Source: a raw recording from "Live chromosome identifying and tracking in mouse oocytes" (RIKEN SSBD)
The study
The authors film single live mouse oocytes in 3D by confocal microscopy for about 10 h of meiosis I and follow individual chromosomes, asking how chromosome size and position on the spindle relate to segregation errors.

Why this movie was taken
It is one of nine control-IgG oocytes, the controls for Trim-Away (antibody-directed degradation) of the cohesin subunit Rec8; Rec8-depleted oocytes are not included. Strain B6D2F1/J; mouse age, IgG dose and treatment time are unknown. Left: maximum projection of 17 planes 1.5 µm apart; magenta, H2B-SNAP (chromosomes); green, tdTomato-CENP-C (kinetochores); overlap whitish. Channel identities are inferred from appearance. Right: transmitted light, middle plane, same field. Each panel is 30.4 µm wide, only part of the oocyte. 200 frames, 3 min apart according to the archive, 0 to 597 min from the start of recording; no printed clock. The stack was apparently top-hat filtered and registered, giving shifting black edges; the field seems to follow the chromosomes, so their travel through the cell is not shown directly. The spindle is unlabelled and may lie at any angle; projection hides depth. Planes were lightly smoothed; contrast is fixed, without bleach correction.

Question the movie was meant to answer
How do chromosomes and kinetochores move, arrange and segregate over meiosis I in a control oocyte?

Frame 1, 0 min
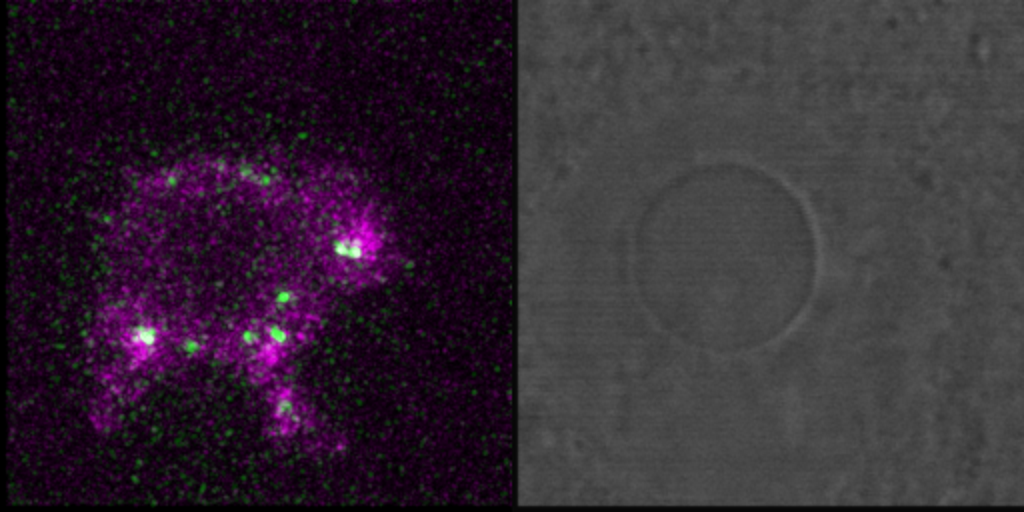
A mouse oocyte is about to attempt meiosis I, in which 20 bivalents, each a pair of homologues joined by crossovers and arm cohesin containing Rec8, must be sorted into 20 and 20. Normally the nuclear envelope breaks down, a spindle forms without centrioles, and sister kinetochores act together so that homologues face opposite poles. Separase then cuts arm Rec8 and the homologues part, while protected centromeric Rec8 keeps sisters paired. Control IgG should leave Rec8 in place, so this oocyte provides the baseline for asking where chromosomes sit and whether they segregate correctly.

The oocyte still appears to be in prophase arrest, at the germinal vesicle stage. The smooth sphere in transmitted light, about 11 µm across, is probably the nucleolus rather than the whole nucleus, which is typically more than twice as wide. H2B-marked chromatin wraps its rim and sends strands outward, leaving its interior dark, as in the "surrounded nucleolus" state of fully grown oocytes. The chromatin is diffuse, with no separate bivalents. About ten CENP-C foci, several beside dense H2B clumps, are far fewer than the 40 expected centromere pairs, so centromeres are probably clustered at chromocentres, although weak or overlapping foci could also lower the count.

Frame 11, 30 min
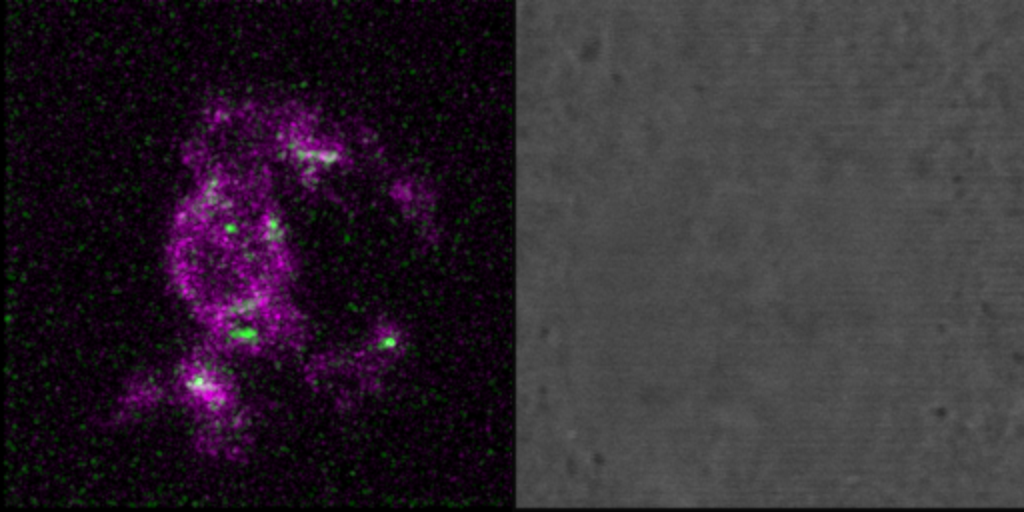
The oocyte is leaving prophase arrest: its nuclear envelope has probably broken down and its nucleolus has dissolved, both between 24 and 30 min. Through 24 min the nucleolus stays about 11 µm wide inside a faint, much larger outline, probably the envelope, and a diffuse CENP-C haze fills that nuclear space at two to three times the level outside. At 27 min the nucleolus is still there but slightly shrunken and oval, about 10 by 11 µm, while the haze has already faded almost to the surrounding level, as if the envelope had become leaky and free CENP-C had escaped. By 30 min both boundaries are gone. Rising Cdk1 activity is known to disassemble the nucleolus and lamina at this stage, but Cdk1 is not measured here. Loss of focus could hide a boundary in the single transmitted-light plane, but would not explain the lost haze or the change in chromatin.

For the first 24 min the chromatin mainly shifts and turns around the nucleolus. By 30 min its H2B shell has shrunk to roughly 8 by 10 µm and looks denser, as if collapsing where the nucleolus was and condensing. Several CENP-C foci are now elongated, perhaps centromere clusters stretching or moving during the scan. No separate bivalents are visible yet.

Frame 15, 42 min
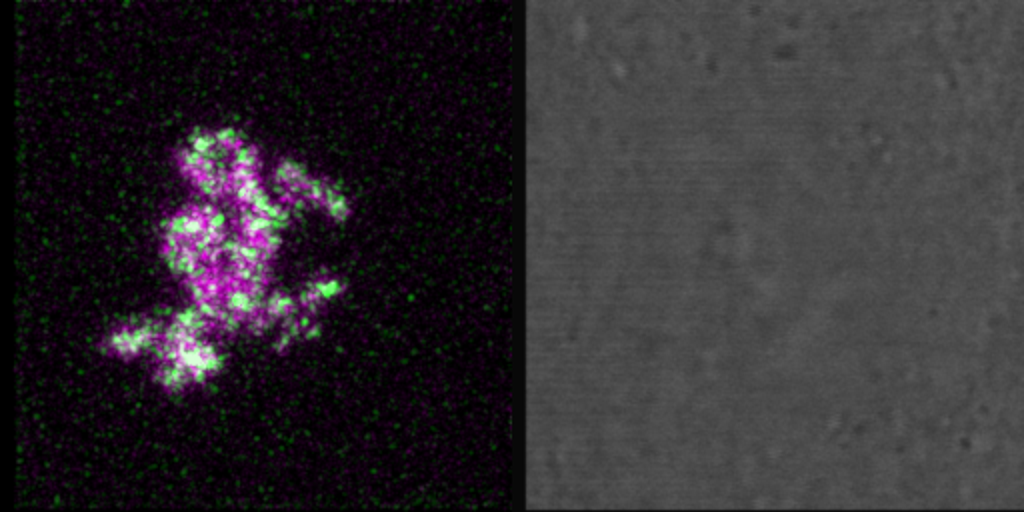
The chromatin is drawing together and condensing, and CENP-C is accumulating all over it just after the envelope has probably broken down. The H2B-marked chromatin shrinks from about 20 by 22 µm to 15 by 16 µm, mostly by 39 min, as its outlying strands pull inward, shorten and thicken. The hollow left by the nucleolus fills in, and no nuclear boundary returns. Condensation probably does much of this; nascent microtubules or actin could also gather the chromosomes, but neither is labelled.

From 33 min, and strongly by 36 min, CENP-C spreads from a few foci into a dense speckle over nearly all the chromatin. That is too broad to be only centromere clusters separating. Between 30 and 42 min its level over the arms rises about eightfold while H2B brightens only about 1.6-fold, so compaction alone cannot explain it. A free pool of CENP-C already shared the nucleus with the chromatin before breakdown without coating it, so access is not the whole cause either: entry into M phase has probably changed how the reporter binds, perhaps through Cdk1, with cytoplasmic protein adding to the supply. In chicken cells CENP-C likewise turns from mobile in interphase to stably bound in mitosis, though at centromeres (PMC8942963). The speckles cannot be counted as kinetochores; only the brighter spots are likely candidates. Individual bivalents remain unresolved, and no spindle axis is apparent.

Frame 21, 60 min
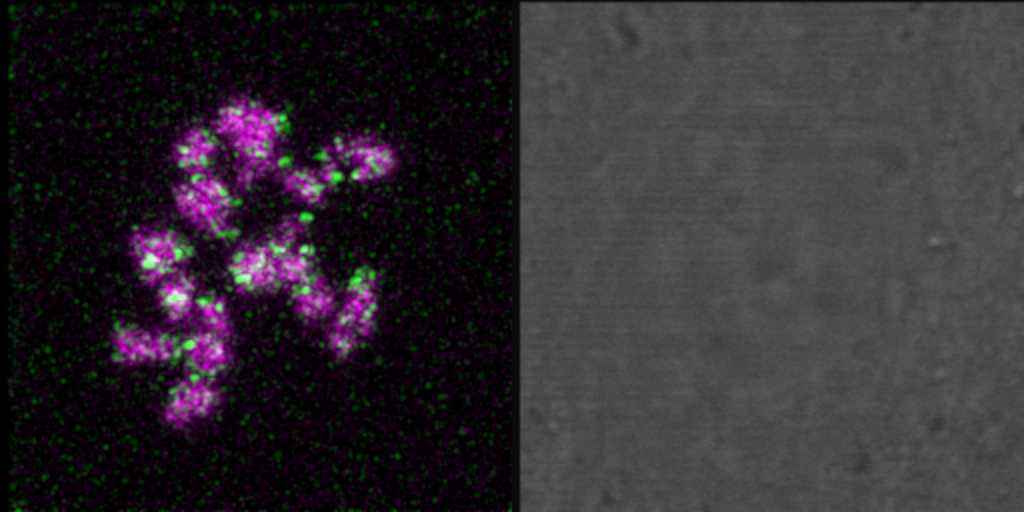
The oocyte is resolving its chromatin into separate chromosomes and spreading them apart, as expected in early prometaphase I. Until 48 min the H2B mass is mostly continuous. Gaps then open, and by 57 to 60 min there are about a dozen or more compact bodies, probably single bivalents plus some that touch or overlap, since 20 are expected. The group widens from about 15 by 16 to 17 by 20 µm while each body stays compact, so the inward gathering has reversed. Condensin and topoisomerase II probably separate the chromosomes, and growing microtubules may push them outward, as in other mouse oocytes; none of these is labelled.

CENP-C speckle thins over the arms while bright foci persist at the edges of bodies. One focus stays at the tip of an outlying body throughout, fitting a centromere on telocentric mouse chromosomes. This supports transient arm binding, because bleaching alone should dim both. Kinetochore pairs and a spindle axis are not yet clear.

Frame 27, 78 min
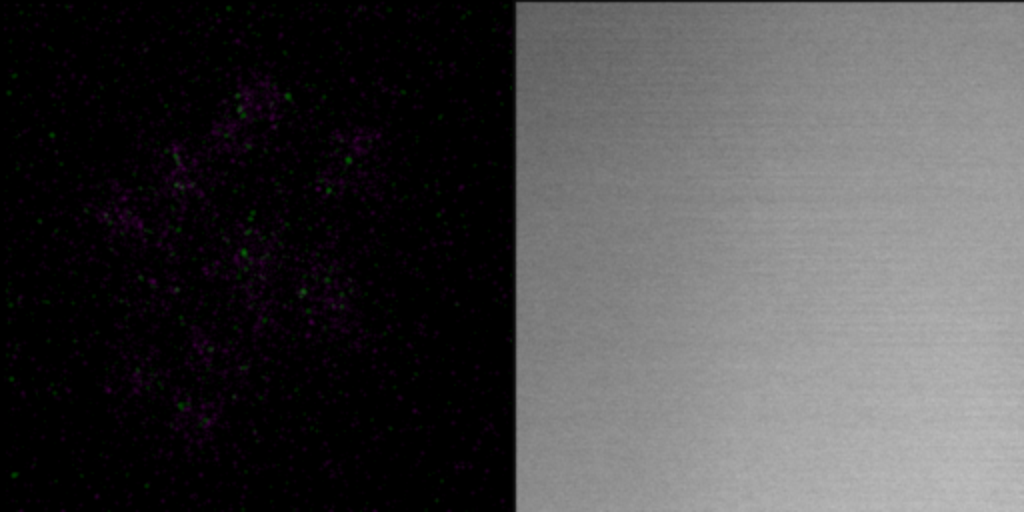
The chromosomes are still spreading and resolving in prometaphase I, slowly and without breaking up their arrangement. From 60 to 75 min the group lengthens from about 20 to 22 µm while its width stays near 17 µm, and most bodies keep the same neighbours. Some H2B-marked masses open into smaller bodies, probably touching bivalents coming apart, although turning in depth could also separate them in projection. Other bodies meet, so this is not uniform expansion. Weak, unorganised microtubule forces would fit, but no spindle axis is evident. Bright CENP-C foci sit mainly at chromosome edges, some just beyond the H2B signal, as terminal centromeres should; homologous kinetochores still cannot be paired.

At 78 min the dimming is probably optical, such as lost focus or a disturbed light path: both markers fade together, transmitted light brightens and loses detail, and faint H2B remains at similar positions. It gives no evidence that the chromosomes decondensed or kinetochores were lost.

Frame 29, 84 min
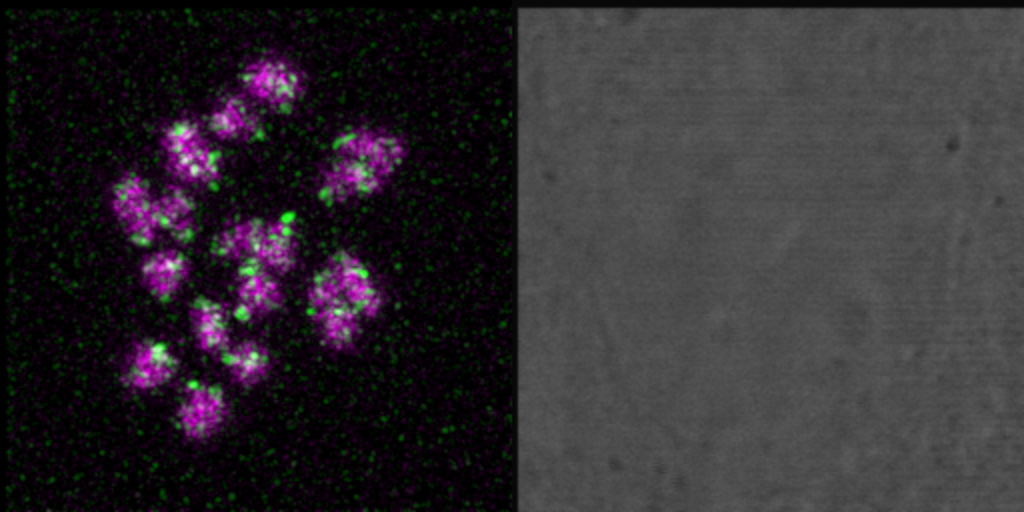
The oocyte remains in prometaphase I, with its chromosomes still loosely spread and no sign of a plate or organised spindle axis. As both markers recover by 84 min, the H2B-marked bodies reappear in the same neighbour arrangement, spanning about 23 by 17 µm, so any further spreading is slight. Their return, together with texture in transmitted light, supports an optical cause for the 78 min dimming. The stronger CENP-C signal at 84 min therefore need not mean new recruitment.

About 14 bodies can be distinguished. The two largest, on one side of the group, look lobed and probably each contain two or more touching or overlapping bivalents, which would bring the total closer to 20. Bright CENP-C foci sit at chromosome edges, and two lie close together beside a central body. These could be neighbouring centromeres, but projection prevents assigning them to homologues. Microtubules may already be contacting kinetochores, but nothing here shows directed pulling or biorientation.

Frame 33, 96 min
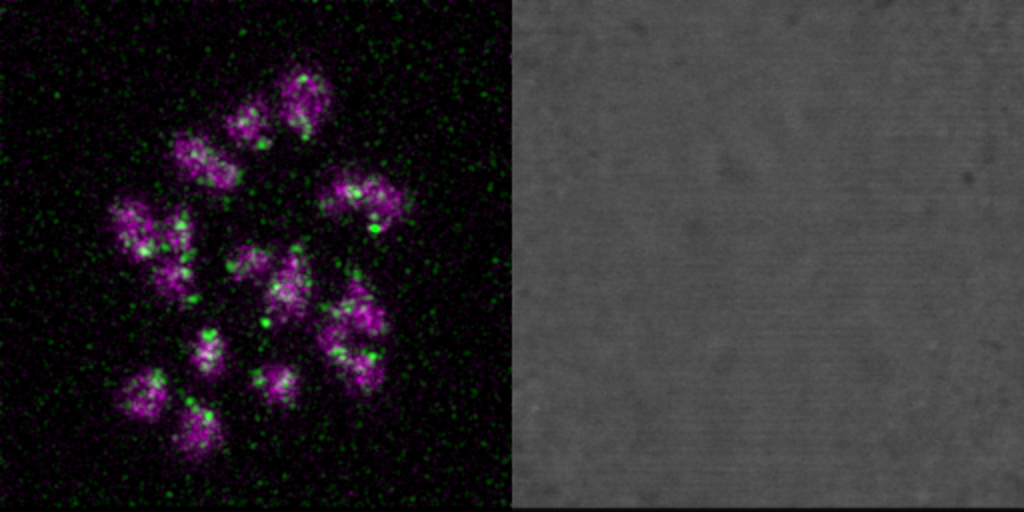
The oocyte remains in early prometaphase I, rearranging chromosomes locally without congressing them. The group stays about 23 to 24 by 18 µm, and most bodies keep their neighbours, so the broad spreading seen earlier has nearly stopped. No shared axis or plate emerges.

Within that stable layout, the two large H2B masses change shape. One opens progressively from 90 min into about three lobes with a gap between them; the other becomes a bent, two-lobed body by 96 min. This supports the earlier reading that they contain several touching bivalents, although the lobes of one bivalent turning in depth could look similar. Near the centre, one body draws apart while its neighbours overlap more.

CENP-C foci persist at several chromosome tips. By 96 min one lies just under 1 µm beyond the central H2B mass, perhaps because a microtubule is pulling a centromere outward and thinning its chromatin. A single projected frame cannot exclude a depth effect, and homologous kinetochores still cannot be paired.

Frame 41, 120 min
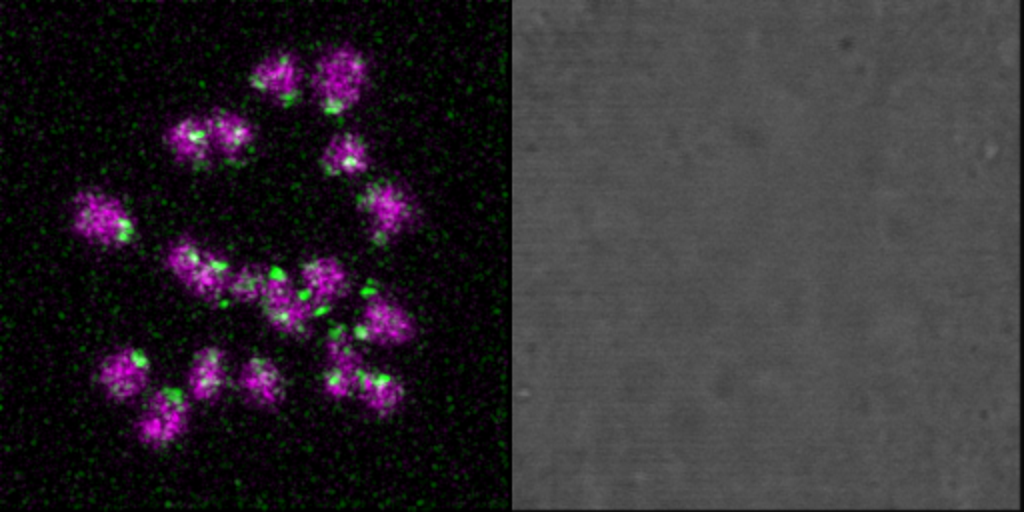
The oocyte's chromosomes are adopting a shared orientation in prometaphase I, with centromeres inward and arms outward. By 111 to 120 min, CENP-C sits as brighter, discrete foci on the group-facing edge of most outlying bodies, while speckle over the arms has thinned. In other mouse oocytes, a growing microtubule ball pushes arms out and gathers chromosomes into a belt around the spindle. This may be the start of that, but no spindle axis or biorientation is evident.

The bent two-lobed mass separates into two bodies by 108 min, each with its own CENP-C, and the three-lobed mass loosens, confirming that both held several bivalents; about 18 bodies are now distinguishable. One outlying chromosome draws away from its neighbours, widening the group to about 21 µm, while those neighbours move in toward the central cluster, forming a loose chain.

The isolated focus at 96 min does not persist, and a similar one-frame spot appears far from chromatin at 108 min, so it is weak evidence for centromere pulling.

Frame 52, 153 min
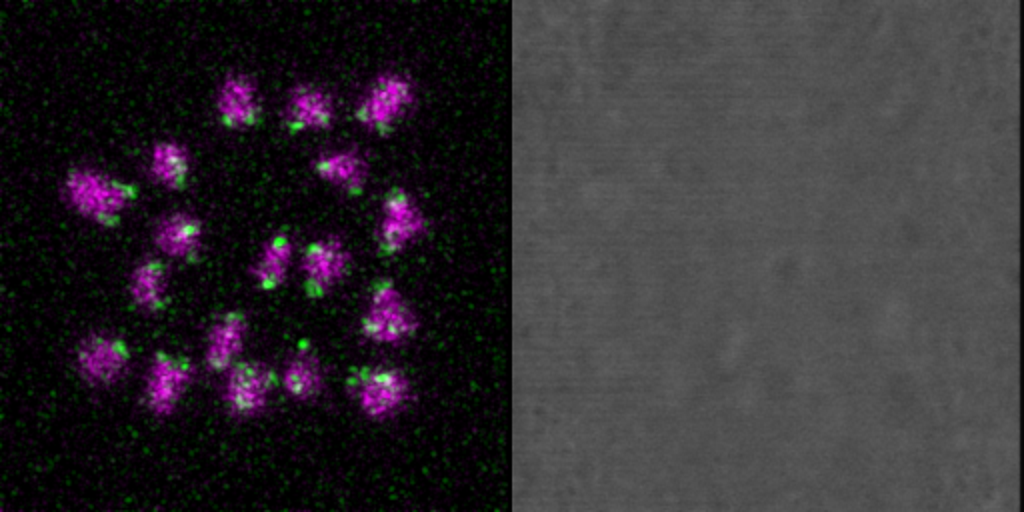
The oocyte's bivalents are spreading around an open space, and the first plausible homologous kinetochore pairs can now be read. The central cluster breaks up fastest between 132 and 138 min: some members move to the group's edge, and a joined pair on the other side separates by 153 min. At 138 and 147 min about 20 bodies can be traced, matching 20 bivalents; overlap leaves about 18 distinct at 153 min. The group reaches its widest, about 27 by 21 µm, near 138 min and is still about 26 by 20 µm at 153 min, with most edge bodies still facing CENP-C inward. Chromosomes coating a microtubule ball would look like this, but the ball is unlabelled.

From 138 min, one slender central bivalent carries CENP-C at both ends, and its neighbour does from 141 min, roughly in parallel. Homologous kinetochores are probably being pulled apart while chiasmata hold them. The slender bivalent's foci go from about 3.7 to 2.6 µm apart, through falling tension or tilt, so stable biorientation is unproven. No plate has formed.

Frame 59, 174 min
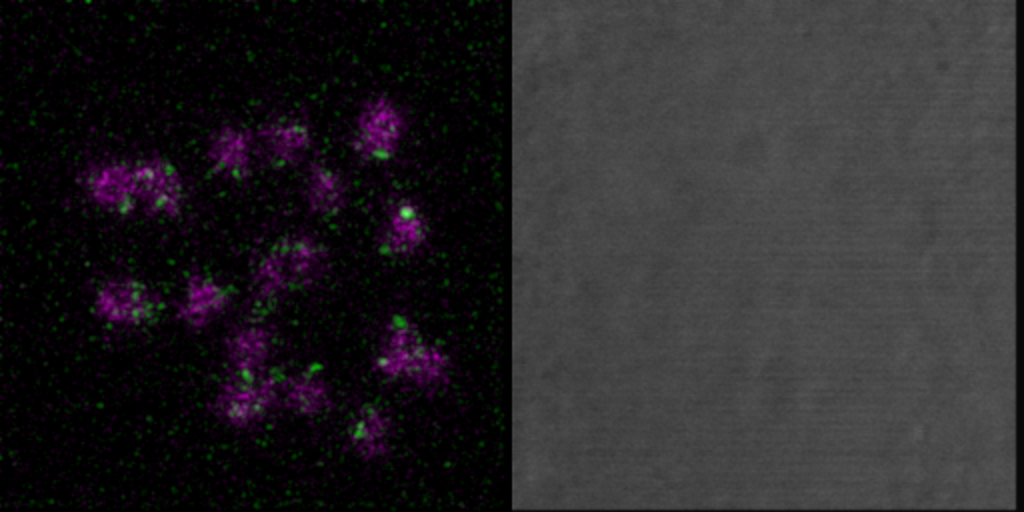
The oocyte is still in prometaphase I, but more bivalents now look stretched between homologous kinetochores along a similar direction, the first hint of a shared spindle axis. The slender central bivalent keeps CENP-C at both ends, its foci about 2.4 to 3.1 µm apart from 153 to 171 min. A bivalent just beside it shows the same pattern from 162 min, nearly parallel, and by 171 min so do two on one side of the group. Opposing microtubule pulls would explain this, although the spindle is unseen and tilt alters the spacing.

The chromosomes have not congressed: the group still spans about 25 by 20 µm. On the opposite side, neighbours gather into two clusters with a widening gap. Between 162 and 168 min a stacked pair becomes three bodies, probably revealing a bivalent hidden by depth.

At 174 min both markers dim, with transmitted light slightly darker, so the weak CENP-C is probably optical rather than kinetochore loss.

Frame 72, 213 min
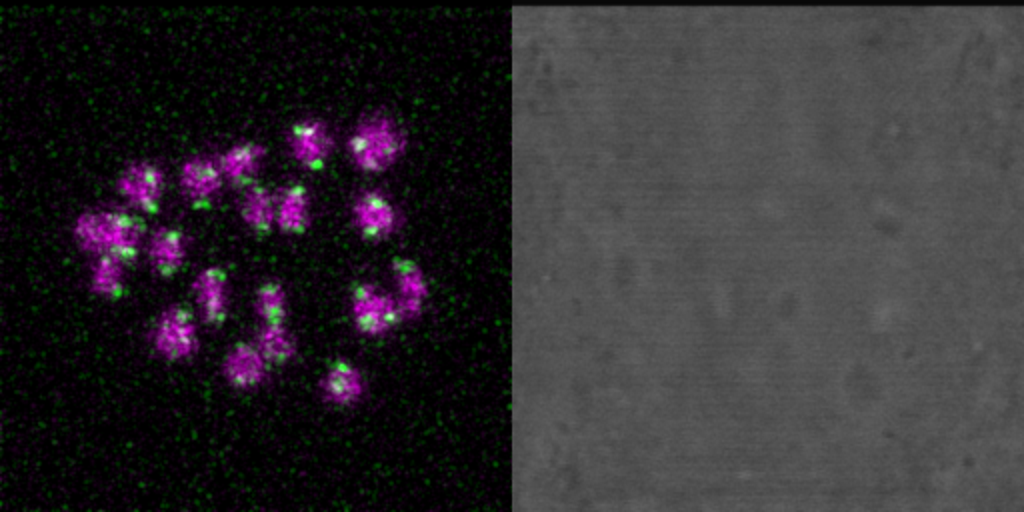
The oocyte's bivalents now appear to form a ring with a shared kinetochore axis, as in the "prometaphase belt" that other mouse oocytes build on the spindle surface before their bivalents are stretched (PMC12457643). At 180 to 186 min a chain of bivalents still crosses the centre. By 195 min that chain has parted and its members have joined either side, leaving an open space that persists at 213 min. The group contracts from about 24 by 19 to 21 by 17 µm, and some 19 or 20 bodies remain traceable.

At least six bivalents carry CENP-C at both ends at 213 min, mostly aligned near the group's short dimension, with foci about 1.5 to 2.6 µm apart. This strengthens the earlier hint of a spindle axis: a belt seen obliquely would show both its opening and such pairs. The whole group turning in depth may contribute, and stable biorientation remains unproven. No tight plate has formed.

Both markers almost vanish at 189 min while transmitted light turns bright, and dim more mildly at 192 and 207 min. They recover each time with a comparable layout, so these losses are optical and kinetochores were not lost, but the moment the chain parts is hidden.

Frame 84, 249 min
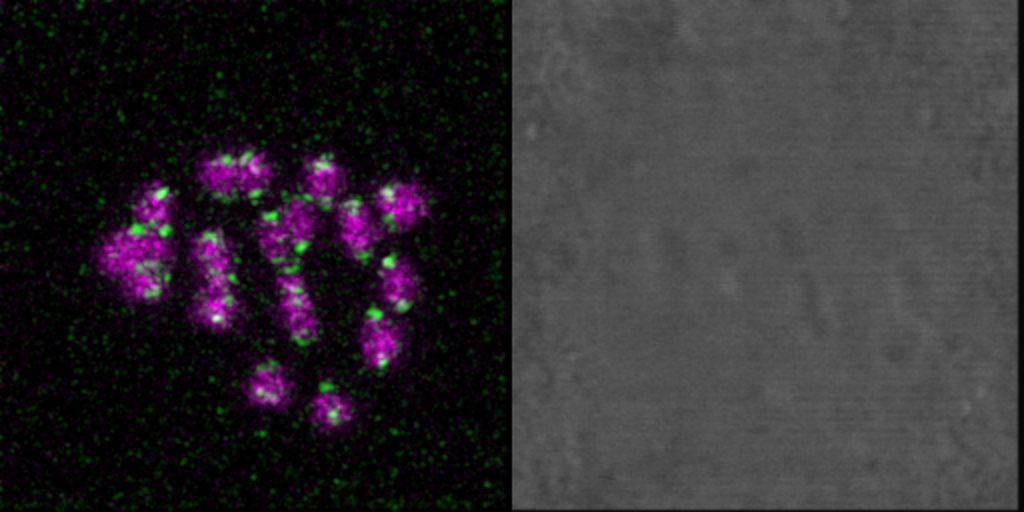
The oocyte is still rearranging its bivalents in prometaphase I, with many stretched along a shared axis but no plate formed. Two central neighbours separate by 219 min, and bivalents then line up end to end across the former opening, forming a column by 225 to 231 min. The opening at 213 min was therefore temporary and is weaker evidence for a stable ring, although bivalents on the near or far side of a belt could also cross it in projection.

The column runs roughly parallel to most readable kinetochore pairs, as expected if bivalents slide along spindle microtubules. Two bivalents at one edge end with CENP-C at opposite ends, about 2.6 to 2.8 µm apart, consistent with opposing pulls. Neighbours also shift and overlap between 237 and 249 min, merging into a large cluster at the opposite edge, so only about 16 bodies are separable. The group tightens slightly, to about 20 by 17 µm. Attachments are probably still being corrected, but biorientation remains unproven.

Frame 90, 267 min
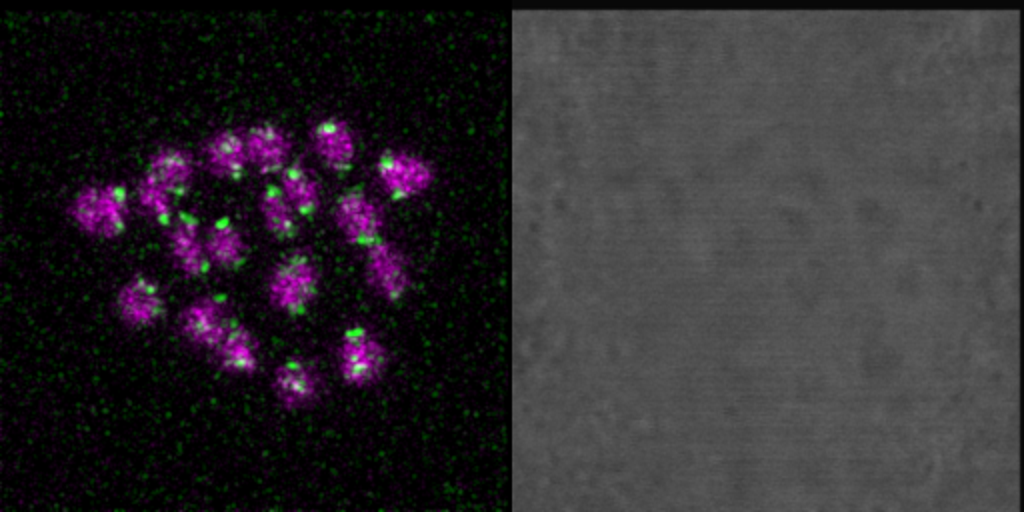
The oocyte is still exchanging bivalents along and around its presumed spindle axis in prometaphase I rather than settling them into a plate. The large edge cluster opens by 252 min, its members drift apart, and the group widens from about 20 to 22 µm. About 18 or 19 bodies are now separable, so the earlier merging was probably overlap rather than aggregation.

Next to that cluster, the end-to-end column comes apart: its lower member moves away to join an outer neighbour, while its upper part resolves from 258 min into two bivalents side by side. One now carries CENP-C at both ends, about 3 µm apart; the other has one clear terminal focus. Another close pair also shows foci at opposite ends, roughly parallel.

Opposing pulls therefore remain plausible, but they do not look stable everywhere: the slender central bivalent shortens from about 4.7 to 3.6 µm and broadens, through lost tension or tilt. Error correction could drive such reshuffling, though attachments are not visible.

